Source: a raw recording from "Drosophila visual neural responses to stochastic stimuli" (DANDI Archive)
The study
The authors altered ion channel expression in single neuron types of the fruit fly motion-detection circuit to ask how the timing of excitatory and inhibitory inputs relates to the speed tuning of motion detection. Mi1 is an excitatory medulla input to T4, the direction-selective cells for light edges.

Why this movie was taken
It is one of many recordings collected to measure visual responses of individual cell types with and without manipulation. Here a living female fly carries RNAi against the sodium channel para in Mi1. Two-photon imaging (930 nm) of the optic lobe shows GCaMP6f in Mi1, brighter when calcium rises. One greyscale panel; scale not recorded. The session used visual stimuli, but what was shown during this clip, and when, is not stored; horizontal stripes or uniform flicker are probably stray stimulus light. The clip is raw frames 1811-2590 of 11577, 4 averaged per frame: 195 frames, about 0.31 s apart, 0-59.69 s, assuming 13 Hz (a header says 3 Hz, taken as an error). Smoothed by 1 px, fixed contrast, enlarged 2x; apparently already motion-corrected, so margins and jumps may remain. No bleaching correction. Orientation may be rotated or mirrored. The clip was not chosen for its content and may be uneventful.

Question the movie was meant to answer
How does calcium in Mi1 neurons with reduced para expression behave over time during a visual stimulation session?

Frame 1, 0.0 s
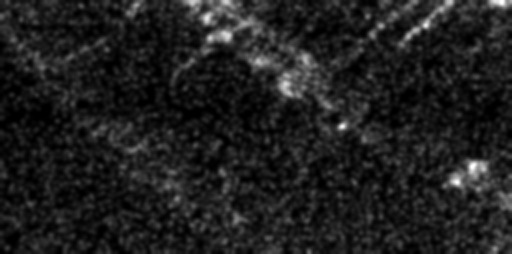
Mi1 neurons repeat once per column of the fly's medulla, each sending a thin neurite inward with arbors in several layers. In other work, the lamina cell L1 releases glutamate onto Mi1, and light increments reduce that inhibition, so Mi1 depolarizes and excites T4 with acetylcholine. The sign inversion is shared: flies lacking the glutamate-gated chloride channel GluClα lose these ON responses, but removing it from the ON cells alone does not, because GABA receptors also contribute (PMC6845231). Mi1 is thought to signal largely through graded voltage changes, yet para, the fly's voltage-gated sodium channel, could amplify or sharpen them. Knocking it down by RNAi asks whether Mi1's calcium responses, and so T4's excitatory input, become weaker or differently timed. GCaMP6f reports calcium rather than voltage, and it lags fast events.

At this moment Mi1 arbors form a patchy, oblique band of knotted terminals, probably one medulla layer, with fine neurites running across the layer's axis near it. A much fainter parallel band may be a second Mi1 layer, and the separate bright cluster to one side probably belongs to other arbors cut by the same plane. Most of the tissue is dim, as expected if calcium is low or few processes lie in focus. Unequal brightness among terminals could reflect calcium, GCaMP expression, depth or, in so dim a frame, chance in the photon count, so one frame cannot show which columns are active, nor how well para was reduced.

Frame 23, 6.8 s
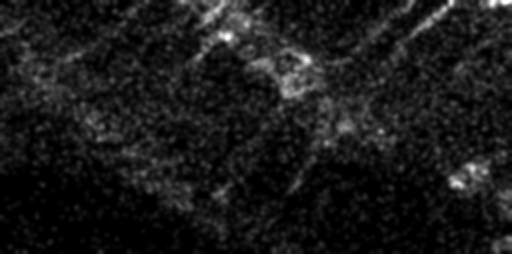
Mi1 shows no clear calcium transient over these seven seconds: the main layer's terminals, the side cluster and the neurites hold their brightness. The gap is not for want of sensitivity. In two other flies with the same knockdown, Mi1 calcium repeatedly rises about five- to tenfold across many columns for roughly a second, which would be unmistakable here. Stray light, probably from the display, fluctuates during the first second, is steady until about 6.2 s, then fluctuates again, so Mi1 apparently did not respond when one stimulus ended and another began. Weak stimulation, receptive fields outside the stimulus or small responses could explain that; para loss cannot be blamed without a control. The darker corner at 6.8 s is part of that stray light.

The terminals seem to change shape, from compact knot to open loops, but differences this size are expected from chance photon counts in so dim a signal. Taken over the whole interval the outlines are stable: the large terminal is a ring with one bright side, and neurites cross from both columns to the faint parallel band, which strengthens the idea that it is a second layer of Mi1 arbors.

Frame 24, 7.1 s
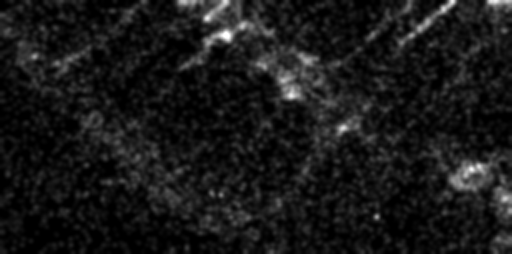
Mi1 still shows no convincing calcium response, although the stray light has been fluctuating for about a second, so a stimulus is probably under way. In this 0.3 s the large terminal seems to turn from loops into a knot, one neurite lengthens, another nearly vanishes, and the side cluster's patches become a ring. Mi1 arbors do not remodel in a third of a second, and calcium would change intensity within a fixed outline.

The tissue need not have moved either. The differences are no larger than chance variation in the few photons collected from each place, which redraws the brightest specks of a dim arbor in every frame; any real shift is a small fraction of a neurite's width. Each terminal's summed brightness says more about calcium, and in the large terminal and the side cluster it stays within its usual scatter of about 5-7%. A large or shared response is therefore absent, but a weak one confined to a single fine branch could go unseen.

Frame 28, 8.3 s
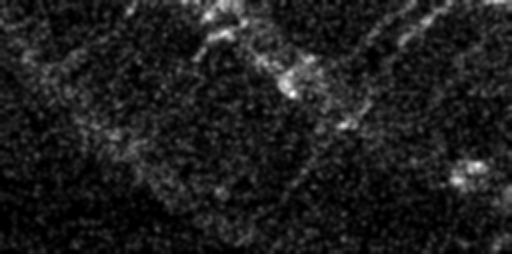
Mi1 still shows no shared calcium rise in these 1.2 s, while the stray light keeps fluctuating. Summed over each arbor, the large terminal, the terminals farther along the layer and the faint band stay within about 5% of their earlier level. Mi1 calcium therefore seems to sit at a resting level, either because the stimulus contains little contrast in these receptive fields or because the responses are too small to see.

The side cluster's patches and rings come and go without their order meaning anything: its lasting form is a ring with two brighter parts, and single frames catch different pieces of it by chance. The brighter patch at 7.7 s is one such piece; the cluster as a whole did not rise with it.

The Mi1 neurite is again visible running from a main-layer terminal toward the faint band and a short way beyond the terminal's opposite side. That is what a columnar neuron should look like when its neurite lies in the plane: one process passing through one arbor layer on its way to another, probably in the same column.

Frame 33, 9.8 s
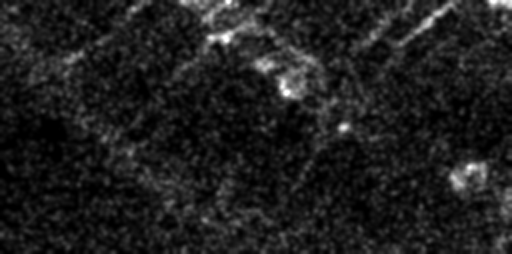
Mi1 calcium still shows no shared rise or decay over these 1.5 s: the main-layer terminals, side cluster and faint band keep their brightness to within a few per cent, so nearly ten seconds have passed without a clear population response. That includes more than three seconds in which fluctuating stray light suggests a stimulus was running.

The large terminal's crescents and rings, and the side cluster's pairs and rings, are different chance samplings of stable arbors. Taken together since the start, both consist of branches around a dim core: the large terminal is a ring, brightest on its inner side, and the side cluster a ring with two bright parts. In the larval medulla, Mi1 occupies a grid around the R8 and R7 growth cones of each column (PMC12346307), so the dim cores could be occupied by other columnar neurons, although this layer of the adult may be arranged differently.

The neurite crossing the layer is present throughout; its breaks in single frames do not mean falling calcium, because a thin process yields few photons. The bright swelling on its course stays visible because it is thicker or better filled with GCaMP.

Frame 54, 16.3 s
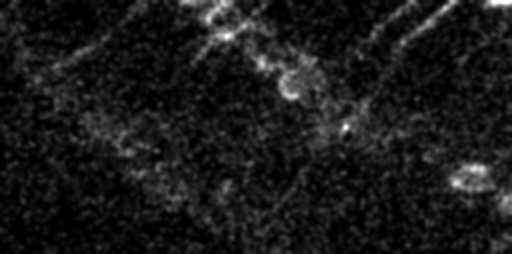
Mi1 still shows no shared calcium rise over these 6.5 seconds, which probably include both the end of one stimulus and the start of the next: the stray light fluctuates until about 11 s, is steady for five seconds and resumes at about 16.2 s. The large terminal's summed brightness stays within a few per cent across this sequence, so neither the stimulus nor its end visibly moves Mi1 calcium. Its apparent cycling from ring to lattice to disc is chance sampling of one fixed outline.

Over the interval as a whole the columnar wiring is plain. The bright straight neurite continues faintly inward to the small swelling, then onward to the faint band, so the swelling is probably a varicosity or branch point on one Mi1 neurite. A second outer neurite reaches the edge of the large terminal and is probably that column's supply, and a faint strand leaves the terminal's inner side. The side cluster lies on the same curving line as the main layer, so it may be another column's arbor rather than a separate structure.

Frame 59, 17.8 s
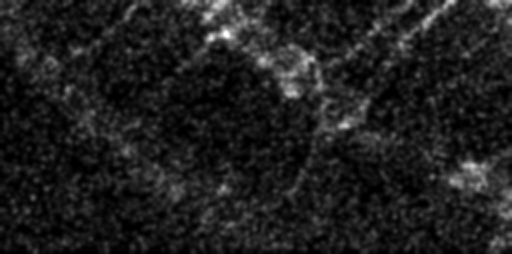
Mi1 still shows no shared calcium rise over these 1.5 s, though the stray light has begun to fluctuate again and a new stimulus is probably running. The large terminal, the terminals farther along and the faint band stay within a few per cent of their earlier brightness. The lattices and loops seen from frame to frame are chance variation around outlines that do not change.

One change is more than chance. The fine branches between the small swelling and the large terminal are about a third brighter than in the first seven seconds, while the side cluster is slightly dimmer. Opposite slow changes at two ends of the same layer fit a gradual tilt or drift of the brain through the focal plane better than a visual response, though local calcium could contribute.

The anatomy follows: the swelling lies beside a loop of fine branches, joined on the outer side to the incoming straight neurite's path, with a thin process leaving toward the faint band. It is probably the brightest part of one column's arbor, where the neurite gives off its branches.

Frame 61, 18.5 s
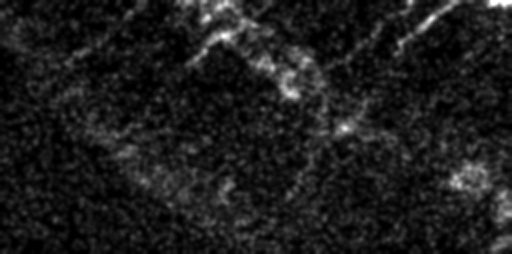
Mi1 again shows no shared calcium rise over these 0.7 s. The straight outer neurite looks brighter near the field edge at 18.5 s and seems to end short of the swelling, but its total signal is within its usual scatter, and the stretch leading to the swelling is simply too thin and dim to show in every frame. The bright structure at the edge beside it is cut off by the field border, where even a slight sideways shift changes how much of it is seen, so its flicker says little about calcium.

The large terminal's brightness stays steady while its appearance goes from loops to patch to crescent, which is what chance photon counts do to a small ringed arbor. The swelling persists with fine processes around it, supporting its place within a columnar arbor. Farther along the layer, a neighbouring neurite runs through its own arbor toward the faint band. Stray light is still fluctuating, so this steadiness probably holds during stimulation rather than between stimuli.

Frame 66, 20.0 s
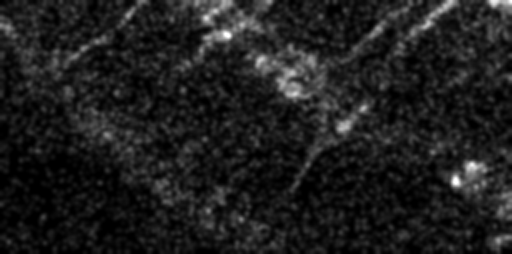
Mi1 still shows no shared calcium rise over these 1.5 s, near the end of what was probably a five-second stimulus. The large terminal is at most a few per cent brighter than at the start and the terminals farther along are unchanged, so any population response is small.

One column is well displayed. By 19.7 s a thin neurite can be followed from the small swelling almost to the faint band, and at 20.0 s its nearer part is sharp, with a second bead on the swelling's outer side, in line with the bright straight neurite farther out. These pieces belong to one path that persists whenever several seconds are taken together, so they are probably one Mi1 cell crossing the layer, with the swelling where its neurite gives off branches. The outer stretch is the faintest part, which is why single frames show a gap there. This supports the two-layer reading without showing that calcium rose along the process.

The large terminal's discs, crescents and lattices, and the side cluster's rings and patches, again carry no change in total brightness beyond their normal scatter.

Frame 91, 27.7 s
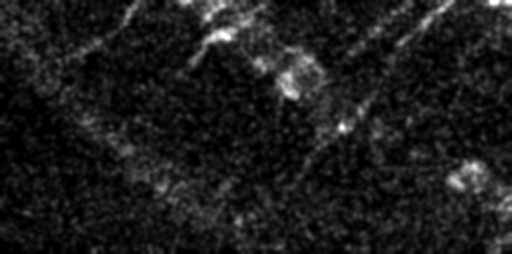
Mi1 shows no rise shared across the layer, but this interval holds one clear slow change. The side cluster brightens by about 15% at 21-25 s and returns by 26.5 s, and the arbor just beyond it at the field edge brightens by about a quarter. The large terminal and the terminals farther along the layer stay within a few per cent. The rise comes just as the stray light turns steady, probably at the end of a stimulus. It could be a small calcium increase in a few columns, but earlier and later stimulus ends bring no such change, and a slight tilt of the brain that improves focus on one side would look the same.

The anatomy is clearer too. The faint stretch outside the small swelling is about half again as bright as in the first seven seconds, so by 26.5-27.7 s the straight neurite can be followed through the swelling and toward the faint band. This gradual strengthening, seen in one thin process, fits slow drift into focus and strengthens the case that these pieces are one columnar Mi1 cell.

The thicker look of the terminal farther along at 27.7 s is a brief fluctuation, hardly larger than many others.

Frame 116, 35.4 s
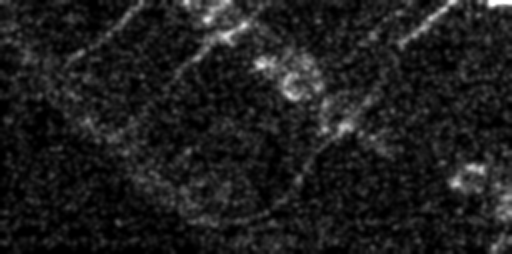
Mi1 calcium again shows no sustained shared rise over these 7.7 s, which span the end of a probable stimulus at about 31 s and steady light afterwards. The large terminal stays within about 5% of its earlier level. The side cluster, now about 15% below its starting brightness, and the swelling's column, about 30% above it, continue to diverge, as expected if the brain is slowly tilting or drifting through the focal plane; bleaching could add to the dimming but not to the brightening.

The two-layer reading is well supported. By 34.2-35.4 s the neurite leaving the small swelling curves all the way into the faint band and runs along it, and the same course holds across the whole interval. A single Mi1 cell therefore probably links both layers. In other work Mi1 has dendrites in M1 and M5 and its output in M9-10 (PMC6845231), and T4 dendrites lie in M10 (PMC5435463). If the main layer is M5, the faint band could be the M9-10 output site, its dimness reflecting sparse branches or depth as much as low calcium.

At 35.4 s fine branches flank the swelling on both sides, as expected for a columnar arbor around its neurite.

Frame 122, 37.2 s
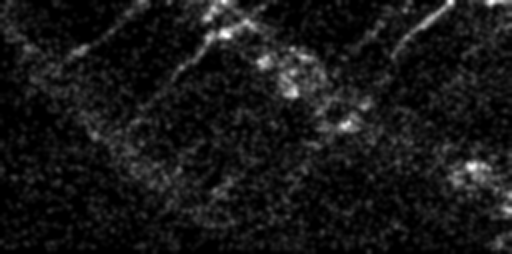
Mi1 shows no shared calcium rise over these 1.8 s, although the stray light starts fluctuating again at about 36 s and a new stimulus has probably begun. Summed brightness in the main layer does not step at that onset. The inward neurite from the small swelling looks almost absent at 37.2 s while the one farther along looks sharper, but each differs from its own average by no more than its ordinary frame-to-frame scatter, and the two vary independently. There is no exchange between columns to explain.

At 35.7 s the bright outer neurite runs almost unbroken into the swelling and out toward the faint band, further evidence that these pieces belong to one columnar Mi1 cell. At 37.2 s the swelling sits on the rim of a loop of fine branches around a dim core, like a smaller version of the large terminal. The loop is a lasting feature rather than a single view. The neurite probably runs along one side of its column's arbor, with the branches perhaps wrapping unlabelled processes of that column.

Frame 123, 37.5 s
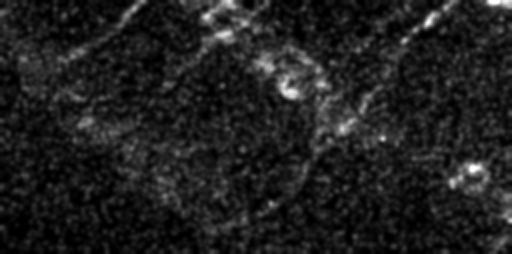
Mi1 shows no shared calcium rise over this 0.3 s, early in what is probably another stimulus. The neurite that had almost vanished at 37.2 s can now be followed, with small gaps, from the outer side through the small swelling and along a curve into the faint band, while the neurite farther along looks shorter. Neither has changed beyond the scatter expected from so few photons, and calcium does not move between columns this way; both neurites are present throughout.

The restored view again supports one Mi1 cell linking the two layers. Its inward part leaves beside the swelling rather than straight from it. That bend just inside the main layer recurs whenever several seconds are considered together, so the neurite probably does turn within its arbor before heading inward.

The side cluster looks like a clear ring, its usual form of branches around a dim core, without an increase in its total brightness beyond normal variation. The loop of fine branches beside the swelling appears broken here only because its dim parts are under-sampled.

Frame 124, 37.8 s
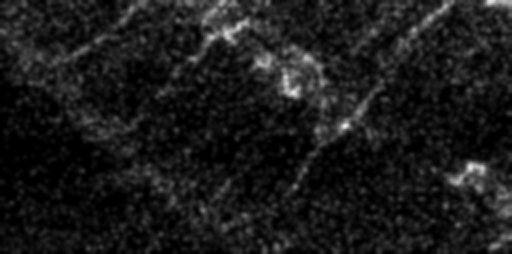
Mi1 again shows no shared calcium rise over this 0.3 s, but parts of several columns are in view together. The neurite through the small swelling runs from the outer side and some way inward, though its curved last stretch into the faint band is too dim to show in this frame. Farther along the layer, another neurite leaves its terminal and runs, with gaps, almost to the faint band, and a third, roughly parallel, reaches that band's far end. This is the repeating, one-cell-per-column arrangement expected of Mi1.

The inward neurite looks straighter at the swelling than it did 0.3 s ago. A living neurite would not straighten that fast, and chance gaps in a thin, dim process are enough to hide its bend, so its course has not changed.

The large terminal looks slightly dimmer and the side cluster's ring opens into a zigzag, but both stay within their ordinary scatter, so neither suggests a calcium response to the fluctuating light.

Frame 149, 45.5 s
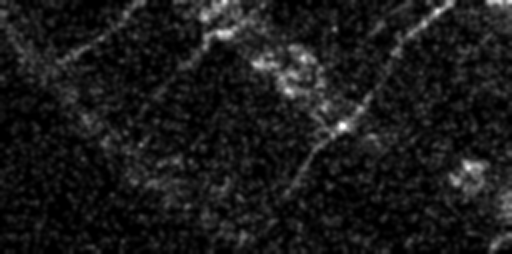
Mi1 calcium still shows no sustained, shared rise over these 7.7 s, in which the stray light fluctuates until about 41 s and is then steady. The spots that look brightest at 40.3 s, in the terminal farther along and on the large terminal's inner edge, last a single frame and are within the range chance allows across so many frames.

What does change is slow. The small swelling's column is still about 30% brighter than at the start, with its outer stretch now nearly twice as bright, while the side cluster has lost about a fifth. The second outer neurite, which reached the large terminal's edge in the first seconds, has lost about half its brightness. The terminal it supplies has not dimmed with it, so the neurite is probably slipping out of focus rather than losing calcium.

The large terminal is a ring with a dim core, crossed by a branch near its outer part that leaves a second small gap; Mi1 branches probably form a mesh around more than one unlabelled process. Fine branches run from the swelling's loop toward the large terminal, suggesting that neighbouring columns' arbors nearly meet within the layer.

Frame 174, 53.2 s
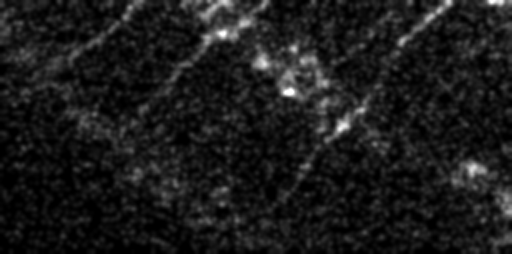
Mi1 calcium again shows no sustained, shared rise over these 7.7 s, although fluctuating stray light from about 46 to 51 s suggests another stimulus. The large terminal's total brightness matches the first seven seconds. The spot on its inner edge at 53.2 s is the brightest part of that arbor at every stage of the recording, so it is probably a fixed thickening or dense branch cluster; its flare in this frame is a chance excess or, at most, a brief local signal.

A second column supports the two-layer reading. At 46.8 s the neurite from the terminal farther along the layer runs to the faint band, where a thin process lies along the band, and the same path holds across the interval as a whole.

The slow divergence continues: the swelling's column is about 40% brighter than at the start and its loop of fine branches clearer, while the side cluster has lost about a quarter and the outer neurite thought to supply the large terminal is now faint. At 49.2 s fine branches nearly bridge the large terminal and the swelling's arbor, consistent with neighbouring Mi1 arbors meeting, although one cell's branch could look the same.

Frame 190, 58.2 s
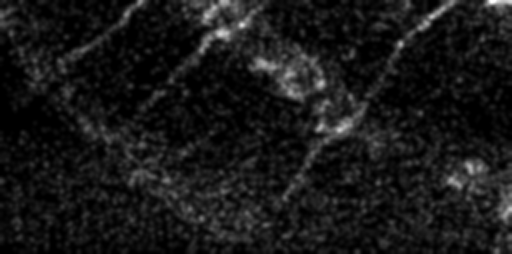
Mi1 calcium shows no sustained, shared rise over these five seconds, so almost a minute has passed without a clear population response, including a new onset of fluctuating stray light at about 56 s. The bright spot on the large terminal's inner edge stays in place and simply varies in strength from frame to frame, as does the small swelling, which looks compact at 54.8 s and elongated by 55.7 s. Their fluctuations are independent and no larger than photon counting predicts, so they report neither a moving varicosity nor a calcium event.

The swelling's column again looks like a small mesh beside its neurite, and this loop is now about two thirds brighter than at the start. The side cluster has lost a third over the same time. The opposite trends point to slow drift in depth or tilt, with perhaps some bleaching in the dimming parts. The neurite itself runs from the outer side through the swelling and partway inward.

The faint band can be traced across several columns, as expected if neighbouring Mi1 arbors tile a second layer. It is no brighter than before, so its clearer outline at 58.2 s does not mean rising calcium.

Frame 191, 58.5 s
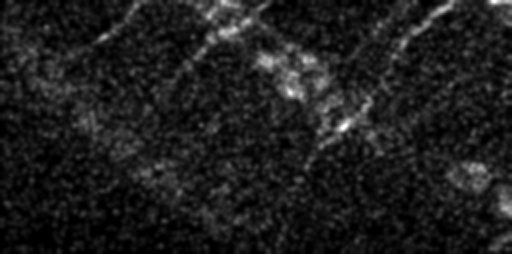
Mi1 shows no shared calcium rise over this 0.3 s, although stray light is fluctuating. The small swelling looks brighter and more compact, and the spot on the large terminal's inner edge looks brighter than a frame ago. The spot, however, has only returned from an unusually dim frame to its ordinary level, and the swelling is within its usual scatter. The large terminal as a whole is unchanged, the side cluster does not brighten, and the terminals farther along do not follow. GCaMP6f could rise this fast, but there is no joint response here to explain, and a small calcium rise in one terminal could be hidden.

The inward neurites look shorter and the faint band more broken because thin, dim processes drop out of single frames by chance. The second outer neurite, hardly visible at 58.2 s, shows again parallel to the bright one and points toward the large terminal. It holds the course it had earlier, when it could be followed to that arbor's edge, consistent with one neurite supplying each column, but it is now much fainter than it was.

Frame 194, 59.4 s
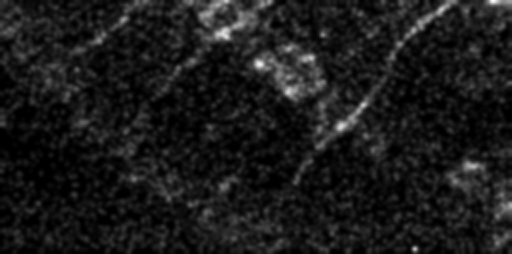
Mi1 shows no shared calcium rise as the clip nears its end. The swelling, the spot on the large terminal's inner edge and the spot on its side toward the next column each look brighter or dimmer in turn between 58.5 and 59.4 s, but every one stays within its ordinary scatter and they vary independently, as separate arbors do when chance photon counts dominate.

The swelling's neurite is one smooth process from the outer side, through the swelling and partway toward the faint band, so its breaks at 58.5 s were not real ends. The neighbouring neurite nearly reaches that band at 59.1 s, again following its usual course.

Over this minute Mi1 calcium has been steady to within about 10-20% for any shared response of about a second, through seven periods of fluctuating stray light. The clear trends are slow and opposite: the side cluster has lost about 40% while the swelling has gained about 40%, which fits drift through the focal plane. Without a record of the stimulus or a matched control, the steadiness cannot be attributed to para loss.

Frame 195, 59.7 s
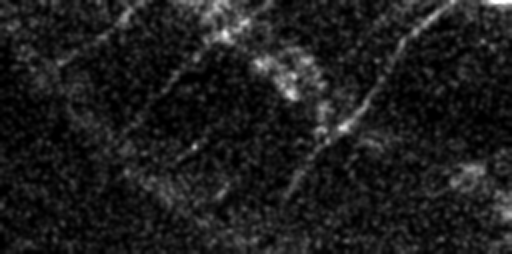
Mi1 ends the clip without a shared calcium rise. The compact spot on the large terminal's side toward the next column looks dimmer than at 59.4 s, but stays within its normal variation, and the side cluster does not brighten. The structure at the outer field edge does, but it is cut off there, so a small sideways shift and local calcium cannot be separated.

Inward neurites are visible in several columns. The neurite from the terminal farther along the layer again nearly reaches the faint band, a third one beyond it can be followed, and the swelling's neurite extends inward as before. Between them lies a short, beaded fragment. It belongs to a faint process that has been present all along and has grown slightly clearer over the minute. Its course points toward the compact spot on the side of the large terminal rather than to that terminal's inner edge, so the spot may be a small arbor of its own column, lying between its larger neighbours. The stretch joining them is not visible. If so, these arbors fit the same two-layer, one-cell-per-column plan.

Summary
Mi1 neurons repeat once per medulla column and carry light-increment signals to T4. In other work, reduced inhibition from L1, through glutamate and partly GABA receptors (PMC6845231), depolarizes Mi1, which excites T4 with acetylcholine; para could amplify these largely graded signals. Here GCaMP6f reports Mi1 calcium after para knockdown. From 0 to 59.7 s no rise was shared across the main arbor layer, the side cluster and the neurites. The rings, meshes and patches that seemed to alternate within 0.3 s were chance photon variation around fixed outlines. Real changes were slow. The side cluster lost about 40%, the swelling gained about 40% and the neurite supplying the large terminal faded by about 80%, while the large terminal stayed within about 5-10%. Gradual drift or tilt through the focal plane explains opposite trends best. At 21-25 s the side cluster alone in the main view rose about 15%, with the arbor beyond it.

The wiring was stable. One process runs from the outer side through the swelling, bends, and curves into the faint band, and a neighbouring column shows a similar inward path, so single Mi1 cells probably arborize in both layers, perhaps M5 and M9-10.

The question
The movie answers this partly. Mi1 calcium was steady: a shared, one-second rise of 20% would almost certainly have shown and one of 10% about half the time, while weaker or single-branch signals could be missed. Stimulus timing is partly readable: stray light fluctuates for about five seconds in every ten (until 1.2, then 6-11, 16-21, 26-31, 36-41 and 46-51 s, and from 56 s). Averaged over six onsets, Mi1 changed by less than about 2%. What was shown, and whether it covered these receptive fields, remains unknown. Two other flies with the same knockdown show five- to tenfold rises of about a second, and a control fly also varies strongly, so para RNAi does not by itself make Mi1 silent. This quiet clip cannot be attributed to it: stimuli may differ, knockdown strength is unknown, and one control clip is not a matched comparison.

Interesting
First, this fly's Mi1 stayed quiet while two others with the same genotype did not. Resting state, stimulus position or tissue health could differ. The contrast is clear, its cause unknown; repeating one known full-field flash in all flies would test it.

Second, Mi1 arbors look like rings or meshes around dim gaps, in the large terminal, the side cluster and the swelling's loop. In the larval medulla Mi1 forms a grid around R8 and R7 (PMC12346307), so branches may wrap unlabelled partners. I am confident of the gaps, not of what fills them; a depth stack with partner cells labelled, or comparison with the connectome, would test this.

Third, the inner band has only about a quarter of the main layer's brightness here, but roughly 0.7 to equal brightness in the two other knockdown flies, at rest and at peak. Para loss alone is therefore an unlikely cause; depth, sparse branches in this plane or expression are likelier. A calcium-independent red marker in the same cells would separate these from calcium.

